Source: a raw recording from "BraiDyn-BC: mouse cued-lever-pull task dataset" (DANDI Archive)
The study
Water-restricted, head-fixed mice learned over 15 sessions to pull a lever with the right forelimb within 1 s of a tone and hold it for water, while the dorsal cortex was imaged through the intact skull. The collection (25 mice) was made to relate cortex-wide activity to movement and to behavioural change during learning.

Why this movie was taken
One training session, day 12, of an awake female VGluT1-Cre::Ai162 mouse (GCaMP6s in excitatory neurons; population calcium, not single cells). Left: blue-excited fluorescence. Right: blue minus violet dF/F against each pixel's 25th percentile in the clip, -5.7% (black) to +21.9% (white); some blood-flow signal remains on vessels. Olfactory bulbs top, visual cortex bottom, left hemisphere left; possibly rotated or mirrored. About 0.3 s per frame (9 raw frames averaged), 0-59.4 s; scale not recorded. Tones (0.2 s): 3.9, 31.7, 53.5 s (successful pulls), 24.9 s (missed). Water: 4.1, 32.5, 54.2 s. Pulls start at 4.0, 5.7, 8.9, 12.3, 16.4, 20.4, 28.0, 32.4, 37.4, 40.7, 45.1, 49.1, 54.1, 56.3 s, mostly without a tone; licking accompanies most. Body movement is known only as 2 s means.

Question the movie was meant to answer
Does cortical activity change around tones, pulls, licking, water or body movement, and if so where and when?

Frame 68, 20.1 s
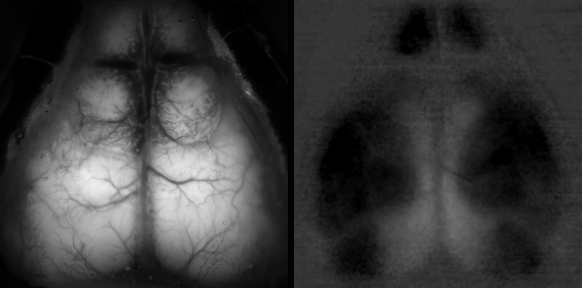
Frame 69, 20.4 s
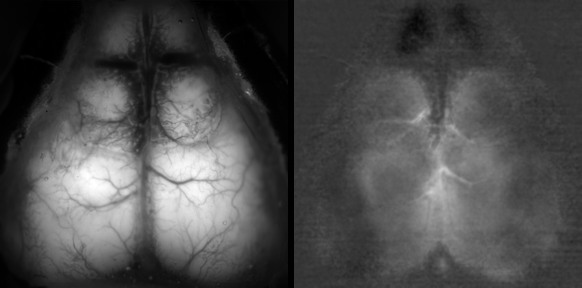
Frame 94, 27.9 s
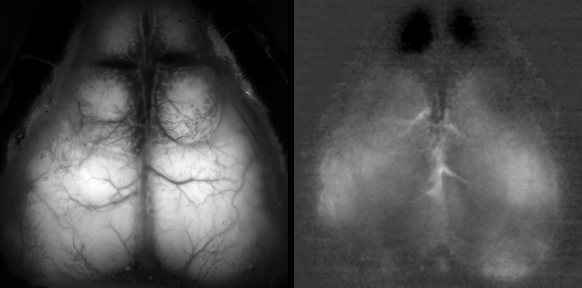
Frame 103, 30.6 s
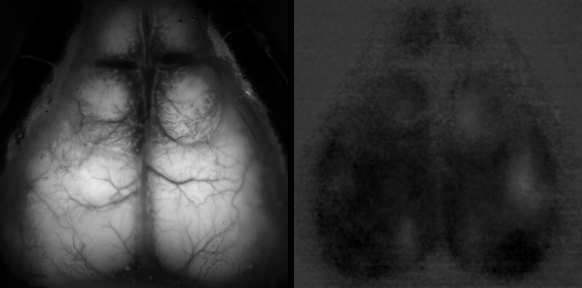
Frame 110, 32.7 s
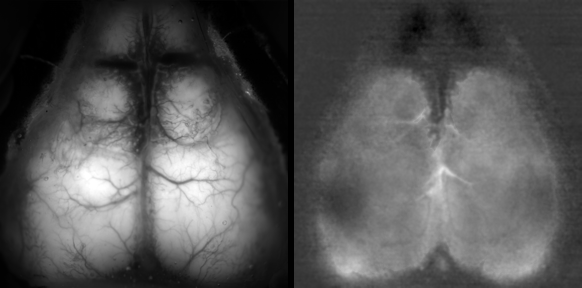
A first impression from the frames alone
The only missed tone arrives in the movement state; all three successful tones arrive with low bulbs. Around the missed tone at 24.9 s both bulbs are high, posterior and limb cortex is still active and frontal cortex is near baseline (25.2 s). Around the successful tones the bulbs are below baseline (3.3-3.9, 32.1, 52.5-54.3 s) and limb cortex is low or only modest. The load sensor average was the clip's highest at 22-24 s, just before the miss. Inference: brain and body state at tone time may decide whether the cue is used, with the bulb signal as a simple state marker. Four trials make this only a hypothesis, but it links the movie directly to performance.

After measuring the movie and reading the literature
The ignored tone followed a burst of movement
The only tone this mouse ignored in one minute came just after a large body movement, with its olfactory bulbs and rear cortex unusually active; in three clips with ignored tones, 5 of 7 came after more movement than any answered tone of the same clip, but only 2 of 7 came with higher bulbs, so the bulb adds nothing clear beyond movement.

A thirsty mouse hears four tones in this minute and ignores one. The pixels confirm that its brain looked different just before the ignored tone: bulbs +8.5% (90th percentile) against -4.6, -3.7 and -1.8% before the three hits, with limb and posterior cortex also highest. Frontal cortex was near baseline before all four, so it does not distinguish them. The difference survives 27 of 27 region and window choices, appears in raw blue light and is not drift. But it rests on one miss, which would be highest of four by chance one time in four.

What cannot be tested comes first: this mouse has no other miss in the clips available, and pupil, face and breathing are absent. Cause and mechanism are untested.

Movement explains the contrast better than the bulbs do. In the 2 s before the miss, load was 2.1, against 0.28-0.82 before the hits. Two other mice supplied six further misses. Counting all seven, 5 followed more movement than every answered tone of their clip, but only 2 had higher bulbs. The movement difference holds without the main clip at 2 s (p=0.005) but weakens at 3 s (p=0.11), was chosen post hoc and includes small differences; it is a lead. The bulb difference (p=0.032 with the main clip, 0.10 without it) vanishes after removing load and time since the last pull (p=0.56). The same mouse succeeded the next day with bulbs at the 96th percentile, though slowly (1.0 s).

Task timing matters too. Tones come only after 3-4 s without a pull, just when this mouse tends to pull on its own, so some hits may be self-timed. The miss lies in the longest gap between pulls, 7.6 s. In this clip bulbs are low before uncued pulls as well, but that recurred in neither of the mouse's other clips nor in other mice. Bulb and load are only weakly related in those two clips (r=0.28, 0.13), so the bulb is not merely a movement trace.

The source paper reports that bulb traces resemble pupil dilation around pulls; I found no hit/miss comparison. The nearest known result is PMC7758730, where mean cortical fluorescence is slightly lower before responded trials than misses. Arousal and movement are known to predict disengagement (PMC11016285), and movement falls before self-initiated lever pulls (PMC9671502). Seen: one pre-miss brain pattern, and a small-sample link of misses with movement in three clips. Inferred: that movement or arousal caused the miss.

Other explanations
1) Coincidence of one miss with a common high-bulb epoch (about 25%). For: 1-in-4 chance; bulb above +5% in 31% of frames; bulb AUC without main 0.65 (24 responses, 6 misses), permutation p=0.134 (1 s) and 0.24 (0.6 s); limb p=0.30-0.56, frontal 0.71-0.89. Against: with main bulb p=0.036 (1 s; the clip that suggested the idea), 0.063 (0.6 s); load trend above.
2) Hits are partly self-timed pulls falling in the cue window (about 35% as a contributor; not exclusive). For: outside cue windows an uncued pull starts within 1 s at 69% of 78 overlapping sampled moments 3-4.5 s after the last pull; tones come only after 3-4 s without a pull; one of 3 hits is 0.1 s after its tone. Against: the same figure is 33% and 90% in this mouse's other clips and 11-40% in other mice; latencies of 0.1-0.3 s are frequent in other mice too, so 0.1 s is not decisive. Not tested with catch trials.
3) Brain state gates cue use with bulb as an independent marker (about 7%). For: of this mouse's 10 tones the two with highest bulb had the slowest responses (3.1, 1.0 s). Against: rho over all 10 is 0.44, p=0.21; a success at the 96th percentile; misses at the 5th and 9th; only 2 of 7 misses above all responses; no effect after load and pull timing.
4) Artefact or blood flow (under 5%): raw blue agrees, drift absent; violet alone not available.

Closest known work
Nearest: PMC7758730 (opened, passages). Same: widefield calcium before a stimulus differs between misses and responses, and mean baseline fluorescence was slightly but significantly lower before responded trials. Differs: stillness enforced before the stimulus, main effect is 3-6 Hz power, no bulb in passages read.
PMC11016285 (opened, passages): pre-stimulus pupil and uninstructed movement predict engagement, with disengagement rising at low or high pupil. Differs: no bulb or cortical imaging in passages read, minutes-long states.
PMC9671502 (opened, passages): widefield calcium predicts self-initiated lever pulls seconds ahead; body movement falls before pulls; 3 s lockout gives 3 s pull intervals. Differs: no tone, no miss.
PMC12307678 (source, opened, passages): bulb resembles pupil; no hit/miss test found.
PMC7378796, PMC3610170 (not opened; search abstracts): bulb output follows breathing and brain state.
Left as new: only the bulb's inclusion in the pre-miss pattern, shown in one trial here and high in 2 of 7 misses.

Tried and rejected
Bulb as independent predictor: gone after load and time since last pull. Frontal as discriminator: AUC 0.45. Bulb or load against response latency over 34 tones: rho 0.13 (p=0.46) and -0.03 (p=0.86).
Low bulb before uncued pulls: 1 of 6 clips (main, 0 of 183 shifts as low); the mouse's other clips p=0.63, 0.60; other mice 0.78-0.91 (3-8 pulls each). Limb low before uncued pulls: 3 of 3 clips of this mouse (p=0.005, 0.000, 0.022), 0 of 3 in others (0.36-0.81), so the measure can find an effect.
Bulb vs time to next pull: rho 0.67 (main; inflated by autocorrelation and by the gap holding the miss), 0.31, 0.10 in this mouse, -0.09 to 0.15 in others.
Label doubts: rec_16131099 47.0 s is called missed but lists water at 47.4 s; 37.5 s is followed by a pull at 38.5 s.
Could processing create it? Ranks are unaffected by linear display or the per-pixel baseline. 9-frame averaging could leak the tone response backward, but only frames ending by the tone were used. Excerpting matters most: the clip holds 4 of 113 trials and 1 of 45 unrewarded ones, so it may not represent the session. ROIs were hand-drawn; bulbs are dim and cropped in rec_16131099.

